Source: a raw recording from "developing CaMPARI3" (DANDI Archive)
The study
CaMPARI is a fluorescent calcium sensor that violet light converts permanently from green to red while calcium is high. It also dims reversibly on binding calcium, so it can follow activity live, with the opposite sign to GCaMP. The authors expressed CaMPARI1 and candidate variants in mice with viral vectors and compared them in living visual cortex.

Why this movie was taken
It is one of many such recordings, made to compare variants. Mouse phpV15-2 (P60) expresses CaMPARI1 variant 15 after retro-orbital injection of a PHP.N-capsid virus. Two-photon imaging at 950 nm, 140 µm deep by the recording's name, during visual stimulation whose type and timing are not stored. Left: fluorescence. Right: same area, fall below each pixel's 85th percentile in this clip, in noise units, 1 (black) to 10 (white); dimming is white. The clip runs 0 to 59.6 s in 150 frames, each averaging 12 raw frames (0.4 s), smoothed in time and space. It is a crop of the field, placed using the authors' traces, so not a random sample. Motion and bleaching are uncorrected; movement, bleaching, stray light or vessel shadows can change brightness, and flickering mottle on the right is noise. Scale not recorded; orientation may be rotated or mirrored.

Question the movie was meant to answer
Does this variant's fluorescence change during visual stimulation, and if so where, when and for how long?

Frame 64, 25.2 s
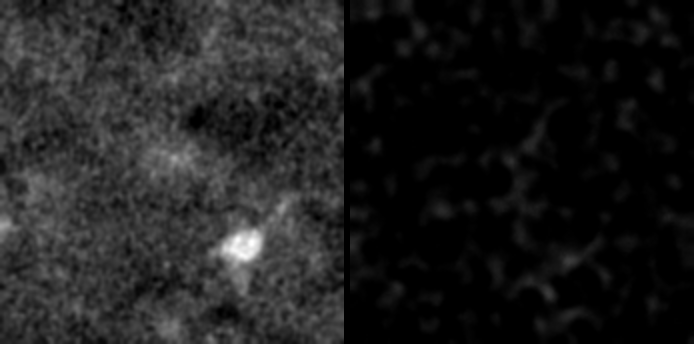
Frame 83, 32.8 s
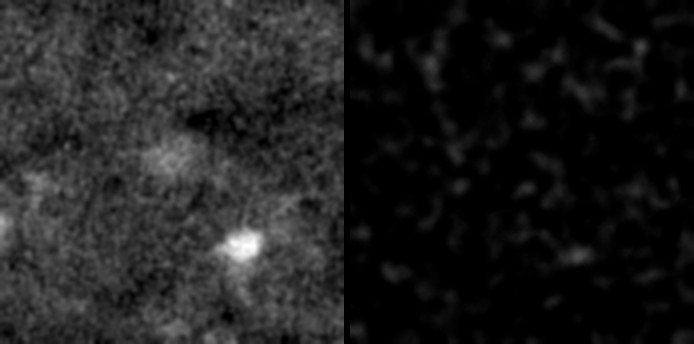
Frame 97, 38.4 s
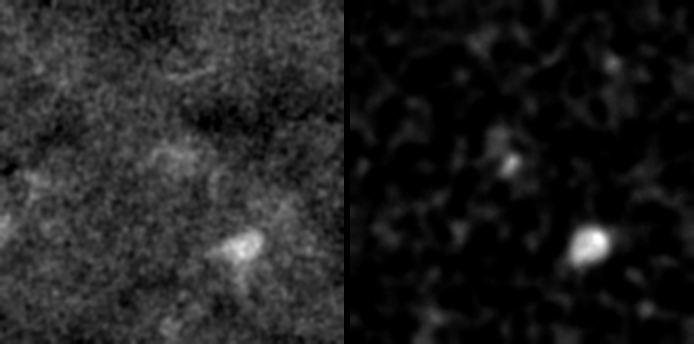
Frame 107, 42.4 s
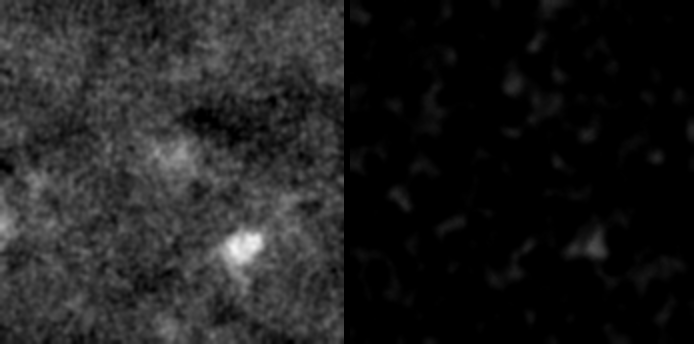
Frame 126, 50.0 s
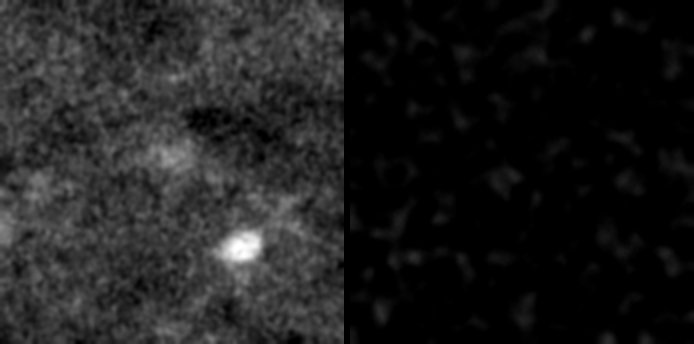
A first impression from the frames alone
One deep, reversible, soma-filling dimming, about twice as large relative to the neuropil as the cell's other dips. Seen: weak dimming over the soma at 34.0 and 35.6 s becomes a saturated cell-shaped patch at 37.2 s, still strong at 38.8 s, fading at 40.8 and 42.4 s and gone by 44.0 s. The soma keeps its place, and the earlier measurements put the fall at about 37% above surroundings while adjacent neuropil changed by about 1%. Known: CaMPARI dims on binding calcium and releases it slowly. Inference: sustained firing loaded the cell for several seconds. The reversal excludes bleaching and permanent conversion. Its plateau could reflect continued firing, sensor saturation or slow unbinding.

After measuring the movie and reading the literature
A neuron dims deeply once, then fully recovers
One visual-cortex neuron carrying a sensor that darkens when calcium rises lost about a third of its light for roughly five to seven seconds and then recovered completely, most likely because it was strongly active, although whether the visual stimulus caused this could not be shown.

No reference dye, electrical recording or stimulus times exist here, so what caused this event is inferred.

CaMPARI darkens as it binds calcium, so an active neuron should dim in place and recover. The bright neuron does this once. Its neuropil-subtracted fluorescence falls at 35-37 s, stays low until about 40 s, and is back by 44 s. The loss is 36% against its bright level, 25% against the two seconds before the fall. It far exceeds anything in 365 soma-shaped patches elsewhere (41.6 against at most 10.9 units). It is about twice an 18-19% dip cut off by the clip start and about three times or more the five others. The first reader's description is confirmed, though the cell was already drifting down.

The obvious artefact is the cell slipping out of focus. Inner and outer soma lose the same fraction, area and edge sharpness do not change, and another bright structure rises. Against this, one process below the soma does not dim, and the upper-right process and faint cell dip slightly. Uniform dimming remains the better account, without proof. Recovery rules out bleaching or permanent conversion as the whole cause. Averaging and smoothing blur the onset but cannot create a dip lasting seconds; the choice of clip prevents any statement on frequency.

Reversible dips occur in five of five other movies, three of three for variant 15, weakly for variant 9.

Did the stimulus cause it? Background fluorescence cycles every 8.0 s in both movies of this mouse, beyond all 2000 surrogates each; two other movies are marginal, one is not significant and variant 9 shows nothing. Its peak lies at the same point relative to raw frame 1 in five of six, and the period matches a published protocol of 4 s grating and 4 s grey. I infer a stimulus-linked background in this mouse, whether neuropil calcium, movement or blood flow. The deep trough fits one 4 s half-cycle, but the soma is not significantly locked (p 0.073 and 0.30), the fall begins about a second early, by the published per-trial measure another trial scores higher, and two of five other cells have their deepest trough elsewhere in the cycle. A stimulus response and a spontaneous event are about equally likely.

The plateau favours continuing calcium over slow unbinding alone (inference). Recovery fits range from 1.3 to 4.1 s, bracketing purified CaMPARI1's 3.4 s. Saturation is unsupported: another variant 15 cell fell to 0.43.

No source paper was found. Grating-evoked CaMPARI dimming in mouse V1 is published for CaMPARI1 and CaMPARI2 in PMC9871923, so this is a new variant showing a known behaviour. The full 321 s recording, folded at 8 and 64 s, would decide the stimulus question.

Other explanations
1. Spontaneous calcium event unrelated to the stimulus, about 45%. For: early onset, one deep event in seven whole or part trials, non-significant timing tests. Against: trough lies within the background's low phase.
2. Axial displacement, about 5%. For: motion uncorrected, no reference fluorophore, and the upper-right process and faint cell also dip slightly (z -2.6 and -2.2). Against: inner and outer core fall equally, half-max area and edge sharpness unchanged, outside gain 0.96, left-edge structure rises.
3. Blood-volume, vessel shadow or illumination change, about 3%. Against: ring changes about 0.9%, vessel patch about 1 unit.
4. Bleaching or permanent conversion as the whole cause, below 1%: full recovery within about 4 s of the trough's end.
5. Reversible photophysical or pH effect in one cell, about 2%. Cannot be excluded without a calcium-insensitive reference.
(Rivals 2-5 compete with calcium; 1 and the stimulus reading divide the calcium explanation.)
Plateau: slow unbinding alone does not by itself give 3-4 s of near-flat trough, so continued calcium is favoured (inference). Recovery time constant is poorly fixed: 1.3 s or 4.1 +/- 1.3 s depending on the fit, bracketing purified CaMPARI1 (k_off 0.29 per s, about 3.4 s); variant 15's value was not found. Sensor saturation is not supported, as a variant 15 cell in another mouse reaches 0.43, though background may differ between cells.
Rival for the 8 s rhythm: stimulus-linked brain movement or haemodynamics rather than neuropil calcium. Scaling with brightness does not separate these, and it was not tested further.

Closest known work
NEAREST, PMC9871923 (opened): CaMPARI1 and CaMPARI2 in mouse V1 dim during drifting gratings at 950 nm, 30 frames/s; 4 s gratings with 4 or 8 s grey, 8 directions, 5 repeats; median of peak response amplitudes -0.105 for CaMPARI1 and -0.072 for CaMPARI2. Same: reversible negative somatic response, same imaging. Differs: direct viral injection, no variant 15, population statistics. Left as new: only that a variant 15 neuron does this, and the 8 s background rhythm in this mouse.
PMC6202339 (opened): CaMPARI2 in mouse V1 with fluorescence responses to gratings, and in vitro k_off of CaMPARI1 0.29 per s, CaMPARI2 1.43 per s. Differs: sensor and 4 s on/8 s blank timing.
PMC5519560 (not opened, search opening only): V1 neuropil responds to moving gratings with OGB and GCaMP6s, more reliably than neighbouring somata. Same: background following the stimulus. Differs: sensor and sign.

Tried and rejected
Stimulus-locking of the soma: not significant (p 0.073 and 0.30), so lowered from the first draft's 60% to 45%. Phase-locking of somatic dips across movies: R 0.74, p about 0.04, phases spread over about 3 s, with mixed fall times and troughs; not claimed. The 8 s rhythm in all movies: clear in only 2 of 6 singly. Second, fainter cell dimming together: z about -4.6 at 38.4 s and -5.7 close by at 38.8 s, but equal or deeper far-field minima occur elsewhere (-6.25, -5.99). A single recovery constant: fits disagree. Dendritic spread: processes lose 20-26% but are dim and could contain soma light; not claimed.

